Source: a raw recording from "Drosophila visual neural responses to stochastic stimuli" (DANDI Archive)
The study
The authors altered ion channel expression in single neuron types of the fly motion-detection circuit, and used two-photon imaging to ask how the timing of excitatory and inhibitory inputs sets the speed tuning of the direction-selective T4 and T5 cells.

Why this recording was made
It is one of many recordings of input neurons, here Tm3, an excitatory medulla input to T4, in control and manipulated flies shown visual stimuli. This is a living female Drosophila with RNAi against the potassium channel slowpoke in Tm3. One grey panel shows GCaMP6f in Tm3 neurons of the optic lobe (brighter when calcium rises; 930 nm excitation). The clip is a 59.69 s excerpt from late in the recording: 195 frames, each averaging 4 raw frames, about 0.31 s apart if the stated 13 Hz is right (a header says 3 Hz). Averaging hides faster changes. What was shown during the clip, and when, is not stored. Frames appear already motion-corrected (black margins or jumps possible); stripes or uniform flicker are probably stray stimulus light. Contrast is fixed within the clip; scale and orientation are unknown. It was not chosen for its content and may be uneventful.

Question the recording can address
Does fluorescence in the Tm3 neurons change over the minute, and if so where, when, and together or independently across the field?

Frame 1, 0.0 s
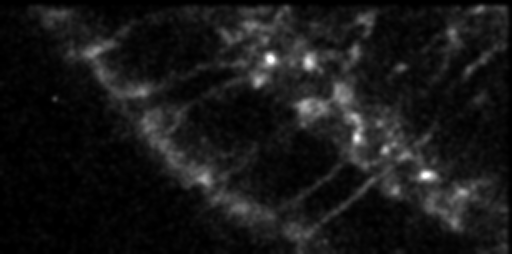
Tm3 neurons are columnar cells that carry brightness increments through the medulla. In other work, L1 drives them through a sign-inverting glutamatergic synapse, and their cholinergic terminals in the deep medulla excite T4 dendrites, with axons continuing to the lobula. Each cell views a small patch of visual space, so neighbouring columns can respond at different times as a stimulus passes. Slowpoke encodes a BK channel, a potassium channel opened by depolarization and calcium that helps repolarize the membrane. Knocking it down in Tm3 could prolong or reshape responses and so alter the timing of T4's excitation, although this single recording cannot show that without controls.

Here GCaMP6f outlines Tm3 neurites in two bands of arbor, joined by thin, roughly parallel processes that are probably axon shafts crossing the medulla. One band is a continuous, dim strip at the neuropil edge; the other is clumpier, with swollen, probably synaptic varicosities. Which band is distal is uncertain, since no cell bodies are clearly identifiable. A few varicosities are much brighter than the shafts and neighbouring arbor, reflecting higher calcium, more indicator or simply better focus. One frame cannot separate these, so this is the reference against which coordinated or independent calcium changes can be judged.

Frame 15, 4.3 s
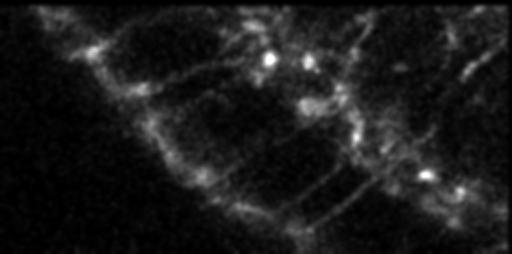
Tm3 neurons switch from low to raised calcium within about half a second. After a quiet stretch from 0.3 to 2.8 s, fluorescence climbs at 3.1 to 3.4 s and is still up at 4.3 s, in both arbor bands together. Opening of voltage-gated calcium channels in whole Tm3 cells would produce this, and a visual input reaching many columns at once is the likeliest cause, since in other work Tm3 membrane potential rises with luminance (PMC8891015). Stray stimulus light is a poor explanation, because the dark area outside the neuropil does not brighten.

The gain differs by place. The outermost node of the edge arbor rises by about 70%, starting one frame before most other sites, while the paired varicosities gain 20 to 30% and the clump below them about 16%. Columns or compartments may differ in drive, resting calcium or indicator load, and unresponsive haze over the denser band would also dilute its change.

Single axon shafts seem to fade and reappear, but signals this faint vary that much with detector noise, so this is neither remodelling nor good evidence of movement. The rise says nothing specific about slowpoke loss.

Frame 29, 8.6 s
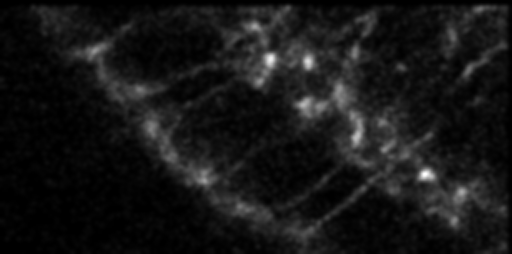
Tm3 calcium stays high for about five seconds and then falls in every column at once. Both arbors hold a fluctuating plateau from 4.6 to 8.0 s, then drop at 8.3 s and further at 8.6 s, when the paired varicosities have lost about 20% and the outermost edge nodes about 35%. Reduced excitatory drive, with calcium channels closing and pumps clearing the terminals, fits a fall this fast; GCaMP6f can follow it.

The plateau does not sag before it ends. In other work the neighbouring ON cell Mi1 answers a step of light with a peak that relaxes to a lower level (PMC13211874), so a stimulus that keeps renewing its drive, such as flicker or motion, may suit this sustained plateau better than one step of brightness. That is a guess, as the stimulus is unrecorded.

The isolated varicosity loses less, about 13%, but its core is near the display limit, which hides part of its swing. The dark area outside the tissue does not change, so falling stray light is not the cause, and the fall in nodes, clumps and varicosities alike is hard to explain by focus.

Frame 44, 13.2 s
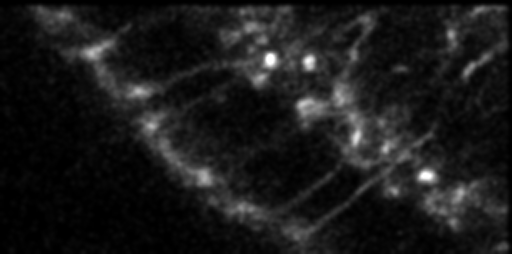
Tm3 neurons rest at low calcium for about four and a half seconds and then switch on again together. The level reached at 8.6 s persists, drifting slightly lower, through 12.6 s. At 13.2 s both arbors brighten within two frames: the paired varicosities by about 27 to 38%, the isolated one by 32%, the edge nodes by 30 to 60% and the clump by 18%. Synchronous depolarization of many neighbouring Tm3 cells would do this.

This onset comes about ten seconds after the one at 3.1 to 3.4 s and has the same pattern of strong and weak sites. A repeating visual stimulus, roughly five seconds on and five off, is now the likeliest cause, although nothing in the recording states what was shown.

The axon shafts also look crisper at 13.2 s. A neurite beyond the clumpy band gains about 55% with the terminals, so rising calcium in the shafts themselves can make them easier to see, and sharper focus is not needed.

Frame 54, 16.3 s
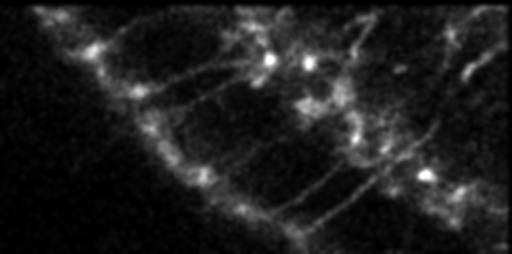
Tm3 calcium stays raised after the 13.2 s onset. From 13.5 to 16.3 s the paired varicosities and the isolated one average about 30% above the preceding low phase, and the outermost edge node about 75%. Continued excitatory drive is needed to hold calcium up for three seconds, because terminals clear it, and GCaMP6f reports the clearance, within about a second.

Shorter fluctuations ride on the plateau. Many sites dip together by part of the response at 13.8 and 15.7 s, and nearly all peak together in one frame at 16.3 s, adding roughly 5 to 25%. Flicker or motion within the stimulus could produce such brief shared events across columns, but a momentary small movement of the brain could as well, and one frame cannot separate them.

The faint shafts that become traceable at 16.3 s do so when the whole network is brightest, which fits more calcium in the axons as well as better focus. Sites still differ in strength: the clump gains only about 17%, so its column may be driven less or its signal diluted by unresponsive haze.

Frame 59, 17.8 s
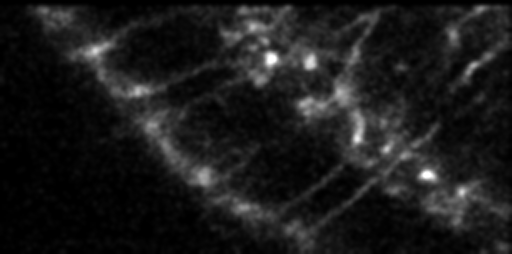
Tm3 calcium relaxes from its brief peak at 16.3 s but remains on the raised plateau in both arbors. From 16.6 to 17.8 s the paired varicosities, the isolated one and the edge nodes sit close to their average since 13.5 s, so the excitatory drive to these columns probably continues.

The columns fluctuate around that level without a clear order. The second of the pair flickers by a few percent and is only slightly lower at 17.8 s, and the outermost edge node loses the extra brightness of the peak without leaving its raised level. Such small steps in one terminal are within what frame-to-frame noise and tiny movements produce, and do not show a separate drop in one column.

The compact edge nodes look more elongated once the peak has passed. When a bright core dims, its fainter branches make up more of the visible outline, so the change need not mean remodelling or a large shift in depth.

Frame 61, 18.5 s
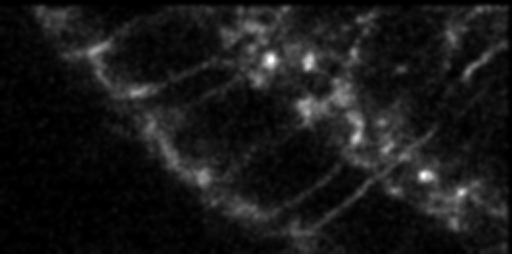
Tm3 calcium begins to fall across both arbors at 18.5 s, about five seconds after it rose. In one to two frames the paired varicosities lose about 13%, the isolated one 18%, the neighbouring clump 15% and most edge nodes 16 to 27%. As at 8.3 to 8.6 s, synchronous loss of excitatory drive followed by calcium extrusion is the simplest cause, and the end of a visual stimulus would provide it.

The neighbouring clump and the axon shaft entering it dim with the rest, so the shaft breaking into faint beads is probably this falling calcium seen in a thin process near the noise limit. No site clearly brightens against the trend, which argues against the optical plane simply moving from one axon to another.

The long shaft meets the edge band at a T-shaped junction, probably where a Tm3 axon gives off lateral branches. In other work, Tm3 arbors spread into neighbouring columns and so pool their inputs.

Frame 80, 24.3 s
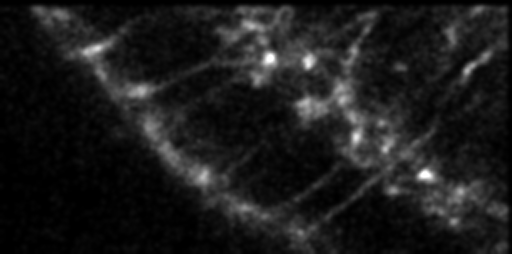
Tm3 calcium completes its fall, rests low, and rises again in both arbors. From 18.8 to 22.8 s most sites stay near their earlier low level, and the varicosities sink by roughly another 10% during that time, perhaps as residual calcium is slowly cleared after the terminals lose their drive. The rise starts at 23.1 to 23.4 s and takes just over a second: by 24.3 s the paired and isolated varicosities have gained about 22 to 25%, the edge nodes 25 to 56% and the clump 12%.

This is the third onset at an interval of about ten seconds, after those near 3 and 13 s. Such regular timing points to a repeated visual stimulus and makes spontaneous activity or random brain movement unlikely. The slower climb than at 13.2 s could mean weaker early drive, or a stimulus reaching the columns one after another.

The second of the pair is briefly bright at 20.3 s, one frame only, so it gives no evidence of a separate column response. The sharper axons at 24.3 s rise with the terminals, as calcium in the same cells would.

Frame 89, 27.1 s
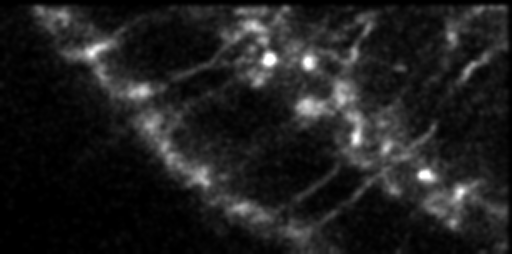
Tm3 calcium reaches and keeps its high plateau in both arbors. From 24.6 to 26.8 s the varicosities and edge nodes stay well above the preceding low phase, apart from one shared dip at 25.8 s, when the pair loses about 10% and several edge nodes 11 to 19% for a single frame. At 27.1 s nearly all sites peak together, by a further 5 to 25%.

Excitatory drive therefore probably continues throughout, with brief fluctuations shared between columns. A fluctuating stimulus could cause both the dip and the peak through synaptic drive to many Tm3 cells. Each lasts about one frame, however, so small tissue movements remain possible.

The clump below the pair follows the same course and gains about 16% at 27.1 s, so its weak response is a difference in size, not a failure to respond. The cores of the first of the pair and the isolated varicosity approach the display limit, so their peaks are underestimated.

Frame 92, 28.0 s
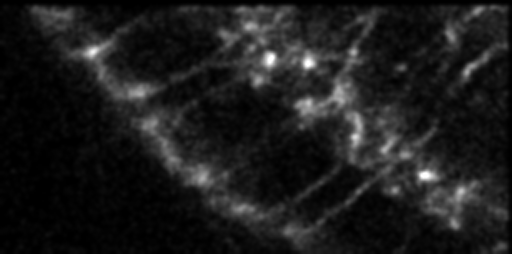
Tm3 calcium drops from the peak at 27.1 s back to its plateau, not to rest. At 27.4 to 28.0 s the paired varicosities, the isolated one, the clump and the edge nodes are all within about 5% of their level before the peak, so the excitatory drive shared by these columns probably continues.

The clump and the node at the far end of the band lose the extra brightness of that peak along with everything else. Channel closure and calcium extrusion after a short extra depolarization could do this, and GCaMP6f is fast enough to follow it. The columns show no clear separate behaviour over these three frames.

A thin neurite linking the clump to its neighbour becomes distinct as the clump dims. That contrast may simply be easier to see once the clump is less bright, so it is weak evidence for a shift in depth and no evidence of growth.

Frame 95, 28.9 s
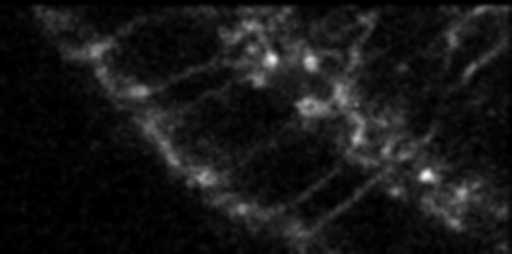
Tm3 calcium falls sharply in both arbors between 28.3 and 28.9 s. The paired varicosities lose about 22%, the isolated one 18%, the clump 16% and the edge nodes 20 to 38%, and a neurite beyond the clumpy band dims by 25%. Loss of excitatory drive followed by calcium extrusion explains a fall shared by terminals and axons. It comes about ten seconds after the fall at 18.5 s and five seconds after the last rise, as the end of a repeated stimulus would.

The first of the pair and the isolated varicosity still look bright because they began near the display limit, but both have fallen with the rest. Movement in depth is a weaker explanation, since no site clearly brightens in exchange.

At 28.9 s the clump briefly shows a darker centre. One frame with this depth of contrast is close to detector noise, so it identifies neither an organelle nor a new shape.

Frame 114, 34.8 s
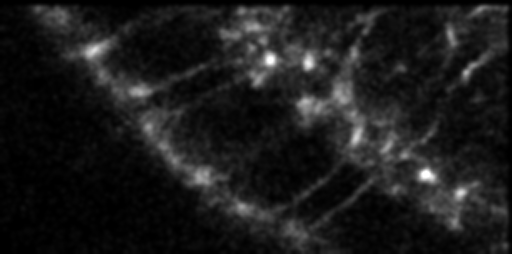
Tm3 calcium rests low in both arbors, sinks a little more, and then rises again together. After the fall at 28.9 s it stays low to 31.7 s, loses a further 9 to 22% at most sites by 32.3 to 32.9 s, and begins to climb at 33.2 s. By 33.8 to 34.8 s the paired and isolated varicosities have gained 32 to 39% and the outermost edge node about 80%. A renewed shared depolarization of neighbouring Tm3 cells is the simplest cause, and this onset falls again about ten seconds after the last.

The columns do not start quite together. The outermost edge node is already past half its usual rise at 33.2 s, the paired varicosities get there about half a second later, and the clump below them stays low until about 34.5 s. A stimulus that crosses visual space would reach columns in turn, although weaker drive to some of them would also delay their rise.

The upper parallel axon shaft dims and recovers with the terminals, as expected if calcium rises along whole cells.

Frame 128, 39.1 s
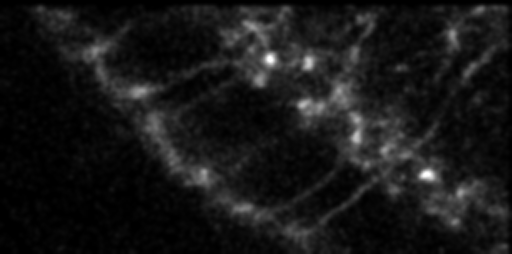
Tm3 calcium holds its plateau until about 37.8 s and then falls across both arbors. A weak shared dip near 35.4 s interrupts the plateau. From 38.2 s the decline spreads through all sites, and at 38.5 to 39.1 s the paired varicosities are down 16 to 19%, the isolated one about 10% and the edge nodes 12 to 34%. The varicosities regain only a small part of this by 39.1 s, and the outermost edge node keeps falling to its resting level. Loss of shared excitatory drive, five seconds after onset, matches the earlier falls near 8, 18 and 28 s.

The isolated varicosity keeps more of its signal than the pair, so its column may lose drive more slowly, but its neighbours flicker enough that the difference is uncertain.

The lower parallel shaft can be followed through the clumpy band and beyond it. Some Tm3 neurites therefore probably do not end there, continuing either toward the lobula or toward a cell body, depending on which band is distal.

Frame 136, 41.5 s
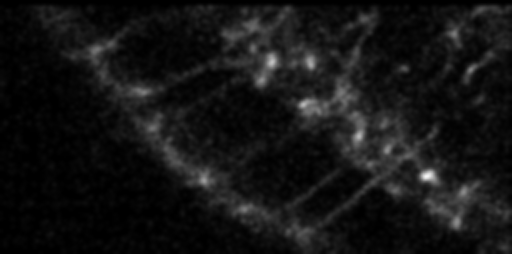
Tm3 calcium stays in its low phase and sinks a little further in both arbors. Both paired varicosities end at 41.5 s about a quarter lower than at 38.5 to 39.7 s, and the edge nodes are 14 to 26% lower. Continued clearance of residual calcium after the loss of excitatory drive would produce such a slow decline, and earlier low phases also drifted down before the next rise.

The isolated varicosity is the exception, losing only about 5%. Its column may keep some drive or clear calcium more slowly, but this is one terminal in one low phase.

The first of the pair lengthens toward a smaller varicosity as it dims at 41.5 s. The picture also shifts sideways slightly around this time, so a small tissue movement may add to its drop and change its outline. The lower parallel shaft again crosses the clumpy band, strengthening the view that this neurite continues beyond it.

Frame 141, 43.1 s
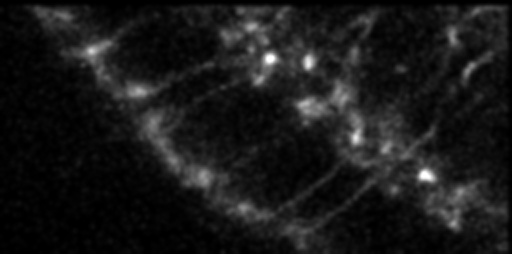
Tm3 neurons switch on again at about 43 s. Calcium stays at its lowest through 42.5 s, starts up in a few terminals at 42.8 s, and at 43.1 s has risen by about 37% in the paired varicosities, 23% in the isolated one, 19% in the clump and 20 to 60% along the edge arbor. Synchronous depolarization of neighbouring columns is the best explanation, and the ten-second interval since the previous onset is again that of a repeating stimulus.

The node at the far end of the clumpy band has barely risen by 43.1 s, and a neurite beyond the band is also late. Their columns may receive the stimulus slightly later or more weakly.

A beaded mid-medulla shaft appears while another neurite breaks up. Single thin processes fluctuate this much within any phase, so these changes hardly weaken the calcium reading, which rests on many separate sites in both bands rising at once.

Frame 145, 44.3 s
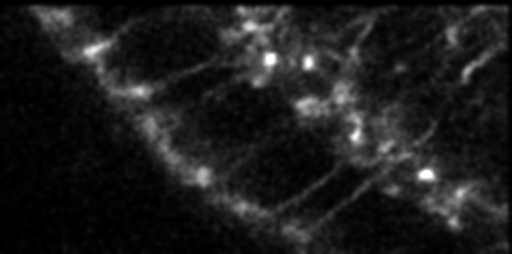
Tm3 calcium holds and slightly extends the rise of 43.1 s in both arbors. From 43.4 to 44.3 s the paired varicosities average about 50% above the preceding low phase, the isolated one 28%, the outermost edge node over 90% and the clump 24%. Excitatory drive must therefore continue, since terminals would clear calcium within about a second once its entry stopped.

The late sites catch up: the node at the far end of the clumpy band is fully raised by 44.3 s. The second of the paired varicosities dips at 43.7 s and recovers, no more than flicker. Nearly all sites brighten in the last frame, a brief shared step that could be extra synaptic drive or a small movement.

The clump gains least again. A weak response that recurs at the same place is more likely a fixed property, such as weaker drive or unresponsive haze, than chance. Persistence of the plateau says nothing about slower repolarization after slowpoke loss without knowing when the stimulus ended.

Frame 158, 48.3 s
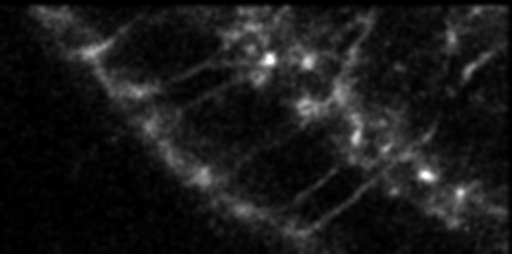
Tm3 calcium stays on its plateau until 48.0 s and starts to fall everywhere at 48.3 s. The plateau fluctuates together across columns, with a weak dip at 45.2 s and a broad maximum at 46.8 to 47.4 s. It shows no lasting decline before its end. At 48.3 s the pair is down 8 to 13%, the isolated varicosity 11% and the edge nodes 10 to 26%. Withdrawal of shared excitatory drive could do this, and the step comes five seconds after onset, like the earlier falls.

The far-end node looks compact and bright at the last frame, but it too has slipped from its plateau. The decline is therefore shared, with outlines changing on top of it.

The small varicosity beneath the first of the pair appears as a ring for one frame, too briefly and too faintly to identify a structure. The shaft running from near the edge arbor toward that varicosity probably belongs to a Tm3 axon bearing or passing it. It is present throughout at the limit of detection and has not newly grown.

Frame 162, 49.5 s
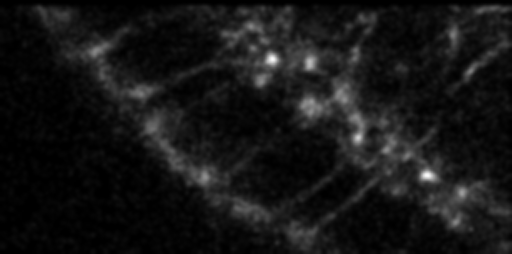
Tm3 calcium falls back to its low level across both arbors. From the first frames, 48.6 to 49.5 s, the paired varicosities are 22 to 28% below their plateau, the isolated one 19%, the far-end node 30% and the edge nodes 22 to 39%. Most of the fall is complete by 48.6 s. Rapid loss of excitatory drive, then calcium extrusion from the terminals, is the simplest cause.

The isolated varicosity and the first of the pair regain part of their signal at 49.2 s and lose it again at 49.5 s. Neither approaches the plateau in a lasting way, so the low phase is shared by all columns.

The ringed varicosity fills in, and thin shafts fade or connect from frame to frame. At low calcium these processes lie near detector noise, so the changes carry little information about depth or growth. One axon shaft joining an edge-arbor node probably links that Tm3 cell's two arbors.

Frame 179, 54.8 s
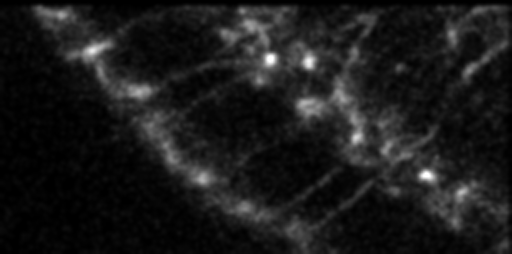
Tm3 calcium rests low until 52.6 s and then rises again, this time in clear order across columns. It is lowest from 51.1 to 52.6 s. At 53.2 s the outermost edge node jumps to about three quarters of its usual response, with the next node rising too, and holds there. The paired varicosities, the isolated one and the far-end node stay at less than half of theirs on average until 54.5 s, and most join at 54.8 s. Columns at that end of the edge arbor therefore lead the others by about a second and a half.

That delay is far longer than conduction along a neuron a fraction of a millimetre long. A stimulus that reached one part of the visual field first could produce it, because neighbouring columns view neighbouring points. A weak early drive that only the most responsive columns register is another possibility.

The onset again comes about ten seconds after the previous one. The branches of the outermost node keep nearly the same layout as it brightens, so focus explains little of its gain.

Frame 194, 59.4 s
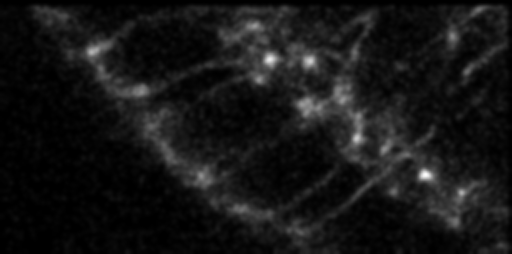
Tm3 calcium holds its plateau to 57.8 s and then returns toward rest in both arbors. Decline begins at 58.2 s, and by 59.1 to 59.4 s the pair is down about 22%, the isolated varicosity 15%, the edge nodes 19 to 28% and a neurite beyond the clumpy band 31%. Loss of excitatory drive followed by calcium extrusion explains a shared fall over about a second. The outermost edge node retains some of its response at 59.4 s, so its columns may be released more slowly.

This is the sixth fall of the minute, each about five seconds after a rise, and the rises themselves recur every ten seconds. Brain movement would have to repeat with that timing and dim all sites together to mimic it, whereas the layout of arbors and shafts is nearly the same in bright and dim phases. A repeated visual stimulus is therefore the likely driver, though its identity is unknown.

Saturation in the brightest cores hides part of their swing, so the isolated varicosity's apparent steadiness is partly optical.

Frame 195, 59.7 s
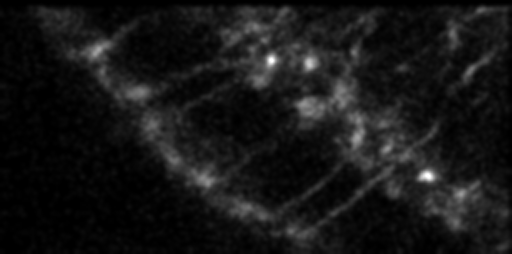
Tm3 calcium stays low in this last 0.3 s, so the fall at 59.4 s holds. The paired varicosities change by 3% or less, the isolated one gains 8%, and the edge nodes move up or down by small amounts. The first of the pair looks sharper, but its total signal is not higher, so its column has not recovered.

The neurons are probably resting between stimulus presentations, with terminals cleared of the calcium they held during the plateau. The clump blurs and thin neurites break into beads or become clearer, as they do in other single frames when the signal is low and noise matters most.

The recording ends with a regular on-and-off Tm3 response, but nothing here shows what slowpoke loss did. Judging that would need the stimulus timing and matched control flies.

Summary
Tm3 neurons carry brightness increments through the medulla and, in other work, excite T4 through cholinergic synapses (PMC8891015). Here GCaMP6f fills two Tm3 arbor bands joined by thin axon shafts, which persist all minute without remodelling.

Tm3 calcium alternates between two states on a cycle of about ten seconds. It is high from about 3.1 to 8.3, 13.2 to 18.2, 23.4 to 28.3, 33.2 to 38.2, 43.1 to 48.0 and 53.2 to 58.5 s, and low between. Rises and falls reach both bands and the axons. The paired varicosities typically gain 25 to 35%, the outermost edge node 60 to 90% and the clump below the pair about 15 to 25%. Plateaus do not fade, so excitatory drive probably continues through each, and most of each fall is over within about a second, as channels close and terminals clear calcium.

The regular timing points to a repeated visual stimulus, about five seconds on and five off. Two control flies recorded in the same study alternate on nearly the same cycle, so slowpoke loss does not create it.

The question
Yes. Fluorescence changes strongly, repeatedly and mainly together: all major sites follow the same cycle, and no region runs opposite to it. Stray light does not explain it, as the dark area outside the tissue stays flat. Nor does focus, as bright and dim phases show nearly the same layout.

Independence appears in size and timing. The same sites respond strongly or weakly each time. At 53.2 s the outermost edge node leads most varicosities by about 1.5 s, and at 33.2 s by about half a second, whereas at 13.2 and 43.1 s most sites start nearly together. Single-frame changes in outline or in faint shafts are mostly noise or slight movement. The stimulus itself remains unidentified.

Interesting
1. Each plateau is sustained, and most sites are slightly higher late than early. In other work the related ON cell Mi1 peaks and then relaxes during a light step (PMC13211874), so flicker, motion or altered Tm3 adaptation could be involved. I have high confidence in the plateau and low confidence in its cause. In the control clips the high phases look more broken into peaks, but the stimuli may differ. Matching stimulus records across several flies would test whether slowpoke knockdown matters.

2. Some columns lead at some onsets (33.2, 53.2 s) but not others. A pattern reaching different parts of visual space in turn would do this. I have moderate confidence in the order and low confidence in its cause. Mapping receptive fields would test it.

3. The outermost edge node changes several times more, in proportion, than the clump. The difference recurs in every cycle, but stronger drive, lower resting calcium or less unresponsive haze could each explain it. A co-expressed red marker or calcium lifetime imaging would distinguish them.

